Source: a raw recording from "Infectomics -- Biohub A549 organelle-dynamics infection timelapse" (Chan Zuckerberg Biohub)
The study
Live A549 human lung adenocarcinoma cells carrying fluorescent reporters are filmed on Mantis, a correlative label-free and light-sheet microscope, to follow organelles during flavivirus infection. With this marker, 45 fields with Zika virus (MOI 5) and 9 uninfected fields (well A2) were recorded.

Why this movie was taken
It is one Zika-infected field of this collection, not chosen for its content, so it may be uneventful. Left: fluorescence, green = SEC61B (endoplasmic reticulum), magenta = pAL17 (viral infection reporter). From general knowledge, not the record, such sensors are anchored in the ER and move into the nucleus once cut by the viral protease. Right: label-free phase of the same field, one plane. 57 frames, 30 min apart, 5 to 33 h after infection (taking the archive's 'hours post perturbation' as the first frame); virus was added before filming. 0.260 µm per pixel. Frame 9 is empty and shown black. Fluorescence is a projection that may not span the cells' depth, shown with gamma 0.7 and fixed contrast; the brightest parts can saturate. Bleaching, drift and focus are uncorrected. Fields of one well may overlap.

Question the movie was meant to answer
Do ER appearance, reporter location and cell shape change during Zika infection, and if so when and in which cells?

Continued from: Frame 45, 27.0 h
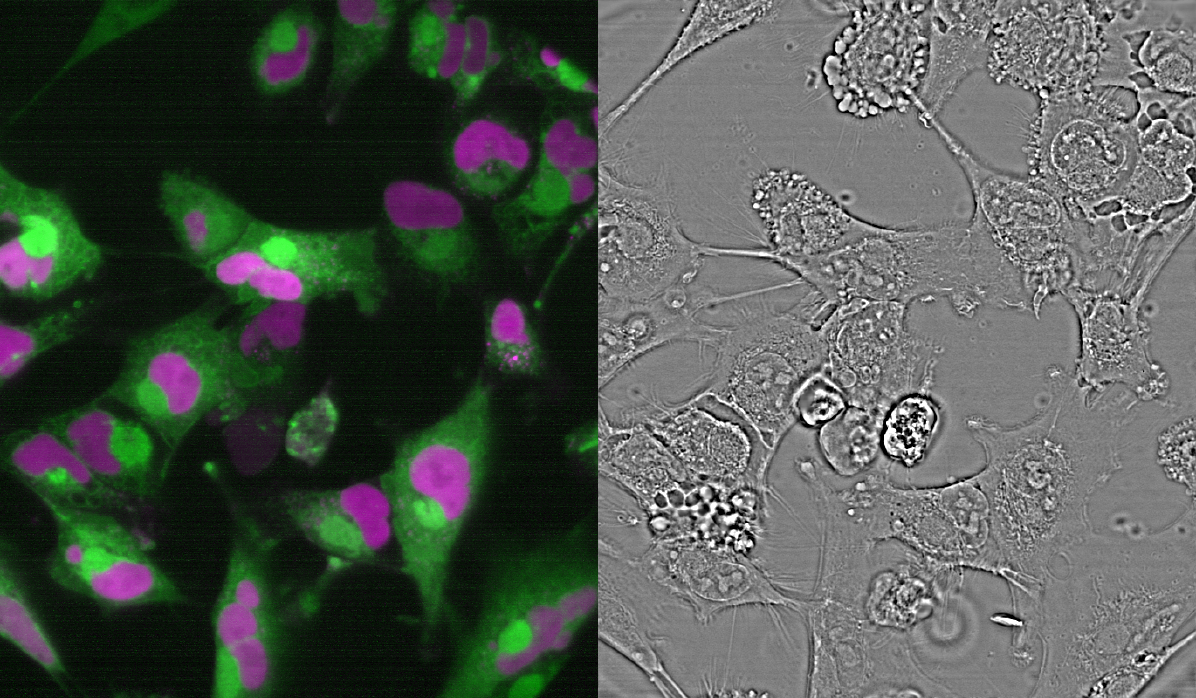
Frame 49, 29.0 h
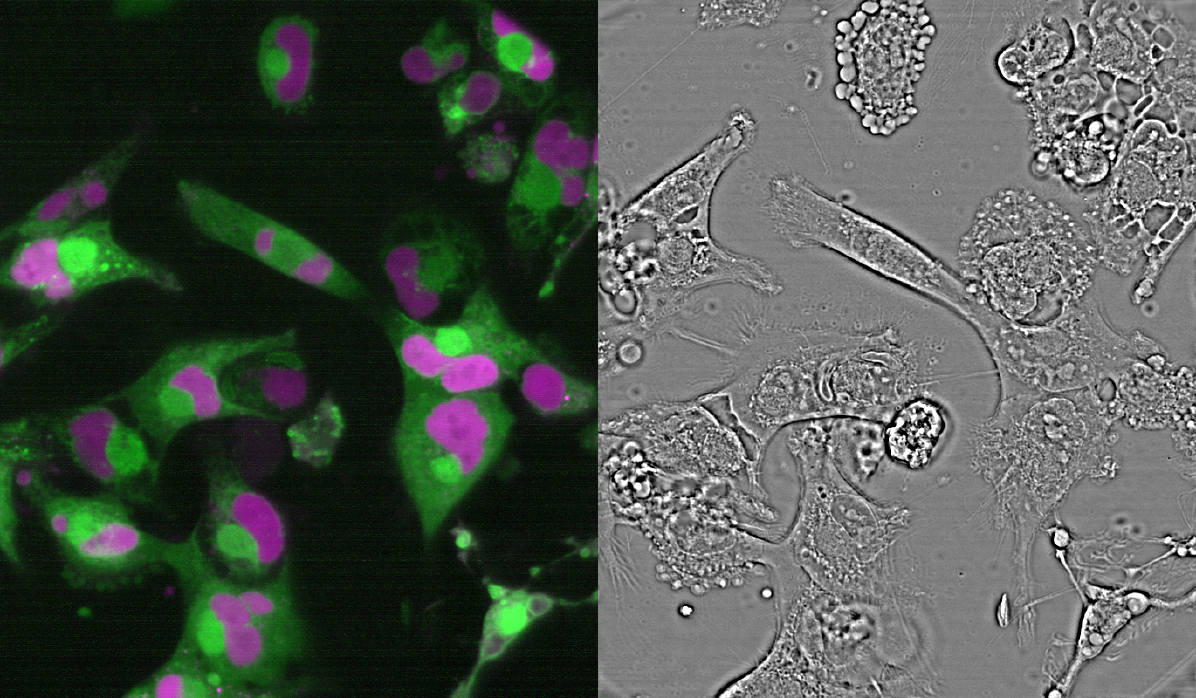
More cells die one at a time, and a compact ER ball gives no lasting protection. The spread lower-right cell, which carries a ball, draws in by 28.0 h, then collapses by 28.5 h into a shrunken core with beaded processes. Its nuclear pAL17 is reduced to small pieces and nearly gone by 29.0 h, while the SEC61B ball stays bright. Soluble reporter has probably leaked or been degraded as the nucleus broke up, whereas the membrane-bound ER mass holds together.

At lower left, one of two adjoining cells breaks up by 27.5-28.0 h, its nuclear pAL17 reduced to fragments. At upper right, the horseshoe-nucleus cell finally dies. It keeps a broad, filled nucleus cupping its ER at 28.0 h, shrinks and blebs by 28.5 h, and by 29.0 h is a speckled, refractile body with small round pAL17 pieces beside it, as expected of apoptotic nuclear fragments. It had released its reporter some 18 hours earlier, so that step does not set a short countdown. Fast, unsynchronised collapse fits virus-triggered apoptosis, though lytic death is possible.

The upper-central cell keeps its bleb ring, ER ball and pAL17-filled crescent nucleus for two hours, long after its tether is lost, favouring sustained cortical blebbing over rapid death so far. The bright-ball cell still crawls, reaching the surviving right-hand comparison cell.

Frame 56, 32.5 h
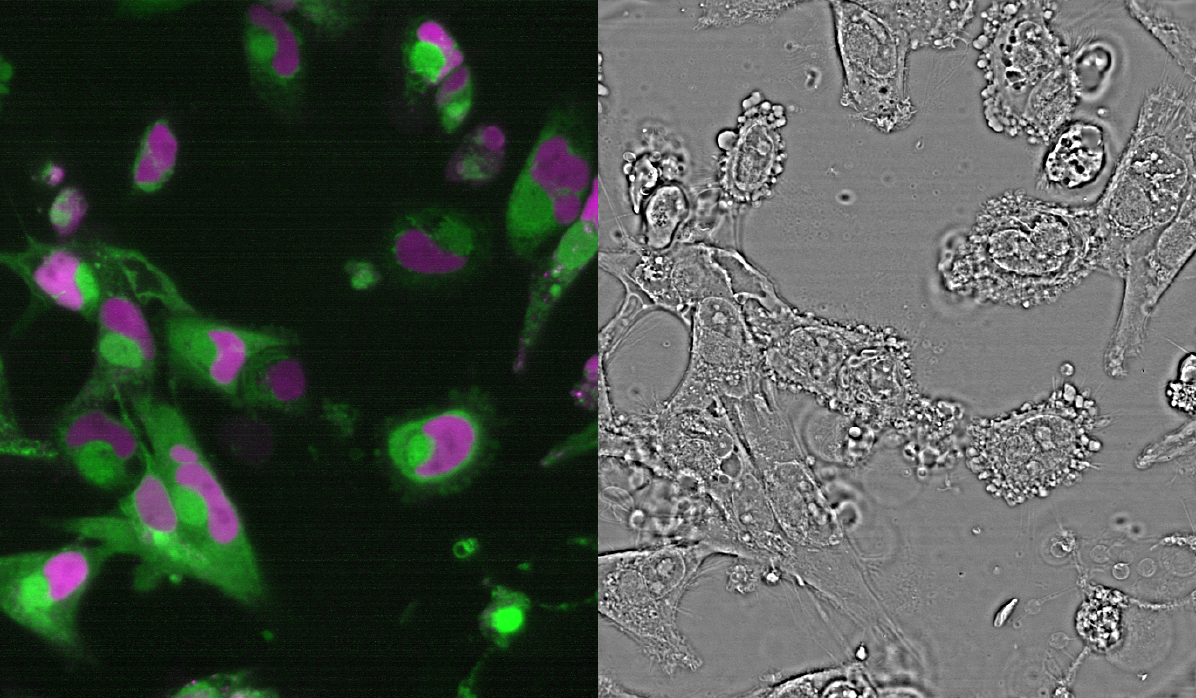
Contraction and blebbing are now widespread, but they do not commit these cells to immediate death. The upper-central cell keeps its bleb ring through about 32.0 h, then respreads and elongates by 32.5 h with its ER ball and crescent nucleus intact, ruling out early death. The surviving right-hand comparison cell instead rounds up by 30.0 h and develops blebs, as does a spindle cell at upper left by 31.0 h. Both keep pAL17-filled nuclei, so cortical tension and lost adhesion are the likelier causes.

True collapse stays abrupt: a bottom-edge cell loses its filled nucleus and becomes a blebbed mass between 31.5 and 32.0 h. The slender mid-field cell disappears by 29.5 h near a new refractile body, probably having died.

Ball-bearing cells still crawl together at lower left. A newcomer with a paler nucleus and looser ER curls around one, then slips past. Its nucleus still holds over three times as much pAL17 as its ER, so it is probably infected but less advanced, not uninfected.

Uninfected fields at this age keep a mesh-like ER, nuclei darker than their ER and a growing sheet that still divides. The sequence of reporter gain, ER collapse and death therefore fits infection rather than ageing or imaging alone, although no independent viral marker confirms it in each cell.

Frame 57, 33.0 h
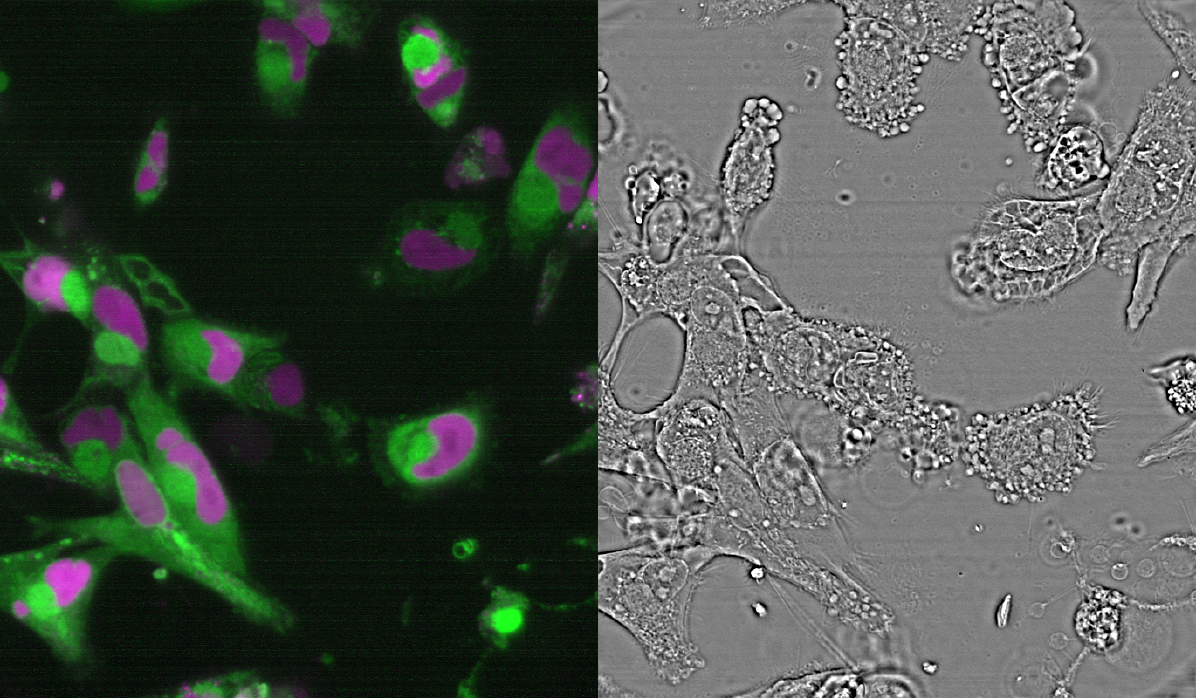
Blebbing now switches both ways within half an hour, as expected if it tracks changing cortical tension rather than marking the final step to death. The upper-central cell, which had just respread, rounds up inside a bleb ring again, while the cell between it and the right edge loses most of its fringe and spreads a smoother margin. Both keep pAL17-filled nuclei and ER balls.

The paler-nucleus newcomer stretches a long, SEC61B-filled process, probably as ER is drawn out along microtubules. Its oval nucleus stays smooth and no ball forms, yet the nucleus holds about five times as much pAL17 as the ER, far above any typical uninfected cell. It is therefore best read as infected but less advanced, with protease active before the ER collapses. At lower left, a small pAL17-positive body appears beyond a ball; a lobe wrapping round it is likelier than fragmentation.

One upper-left corpse loses nearly all of both markers though its outline persists, suggesting late membrane failure.

The movie ends with ER balls and indented nuclei in many survivors, but no synchronised death. Reporter gain came before the ER mass in each of the three cells that could be followed through both steps, the upper central, right-central and right-hand comparison cells. Faint nuclear pAL17 at 5 h also occurs without virus, so it is the later rise above the ER level, not mere presence, that times infection.

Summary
SEC61B marks the ER, where Zika makes and cuts its polyprotein. pAL17 probably starts anchored there and enters the nucleus once cleaved, as similar flavivirus reporters do (PMC12336820). From 5 to 8.5 h the A549 cells divide, migrate and keep a spread, mesh-like ER, and faint nuclear pAL17, also present without virus, is lost and re-imported through mitosis. Release then sweeps the field: the typical nuclear-to-ER ratio of pAL17 is about 1 at 8.5 h, 1.4 at 9.5 h, 2 at 11 h, 4 at 14 h and 6 at 16.5 h, while one uninfected field stays near 0.8 to 33 h and a second shows no comparable rise. ER changes follow. Nuclei indent beside dense ER from about 10.5 h, a first compact ball lies at the left edge by 11.5 h, rings form by 15-16 h, and balls are common by 20-24 h. These fit the modified ER and replication vesicles that Zika gathers at the microtubule-organising centre of A549 cells (PMC13288479). Abrupt, unsynchronised deaths, probably apoptotic, start at the lower-left edge at about 17.5-18.5 h and spread from 22.5 h, leaving a sparse field by 33 h of blebbing or crawling survivors, many with ER balls.

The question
Largely answered: all three features change, in order. Reporter location shifts first, from about 9 h in most cells; ER condenses from about 10.5-14 h; contraction, blebbing and death follow from about 17.5 h. The upper central cell shows the whole course: nuclear and ER pAL17 equal at 9.5 h, a notch at 10.5 h, an ER mass by 14 h, a ring at 15.5 h, a ball at 18.5 h and death at 24.0 h. Timing differs between cells: the left comparison cell gains nuclear pAL17 from 14.5 h, the right-hand one from 17.0 h, with its ball at 21.5 h, and a smooth-nucleus newcomer has released its reporter but lacks a ball at 33 h. Two uninfected fields show no field-wide release, no widespread ER balls and little death, and a second infected well repeats all three changes, so infection is the likely cause. No independent viral marker tests single cells, migration breaks many histories, and the pAL17-poor cell forms a ball without reporting protease.

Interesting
1. Mitosis appears to stop. Several cells divide between 5.5 and 8.5 h, then no clear mitosis follows, whereas uninfected fields keep dividing, one of them to 33 h. Light alone therefore does not explain it; infection may arrest the cycle, although this field also starts denser. Confidence is moderate. A FUCCI cell-cycle reporter and density-matched uninfected fields would test it.

2. ER-ball formation and death are loosely linked. The upper central cell dies about 5.5 h after its ball forms, the horseshoe-nucleus cell some 18 h after releasing its reporter, and a lower-left cell dies at 25.5 h with no prominent ball, while the right-hand comparison cell survives over 11 h with one. In A549 cells, gathering viral vesicles into such aggresome-like clusters has been reported to delay death pathways (PMC13288479), so the ball may buy time. The timings are clear, the mechanism speculative. Blocking HDAC6 while following caspase activity would test it. Cytoplasmic pAL17 puncta fade too, but equally in uninfected fields, so their loss is no infection sign.

3. Blebbing is reversible. One cell, mid-field and later upper-central, blebs and recovers at 22.0-22.5 h, blebs again from 27 h, respreads at 32.5 h and blebs once more at 33 h with its nucleus intact. Changing cortical tension is likely, so blebs alone overcount death. Confidence is high for reversal in this cell, low for cause. Myosin or ROCK inhibition with caspase and membrane-integrity dyes would test it.

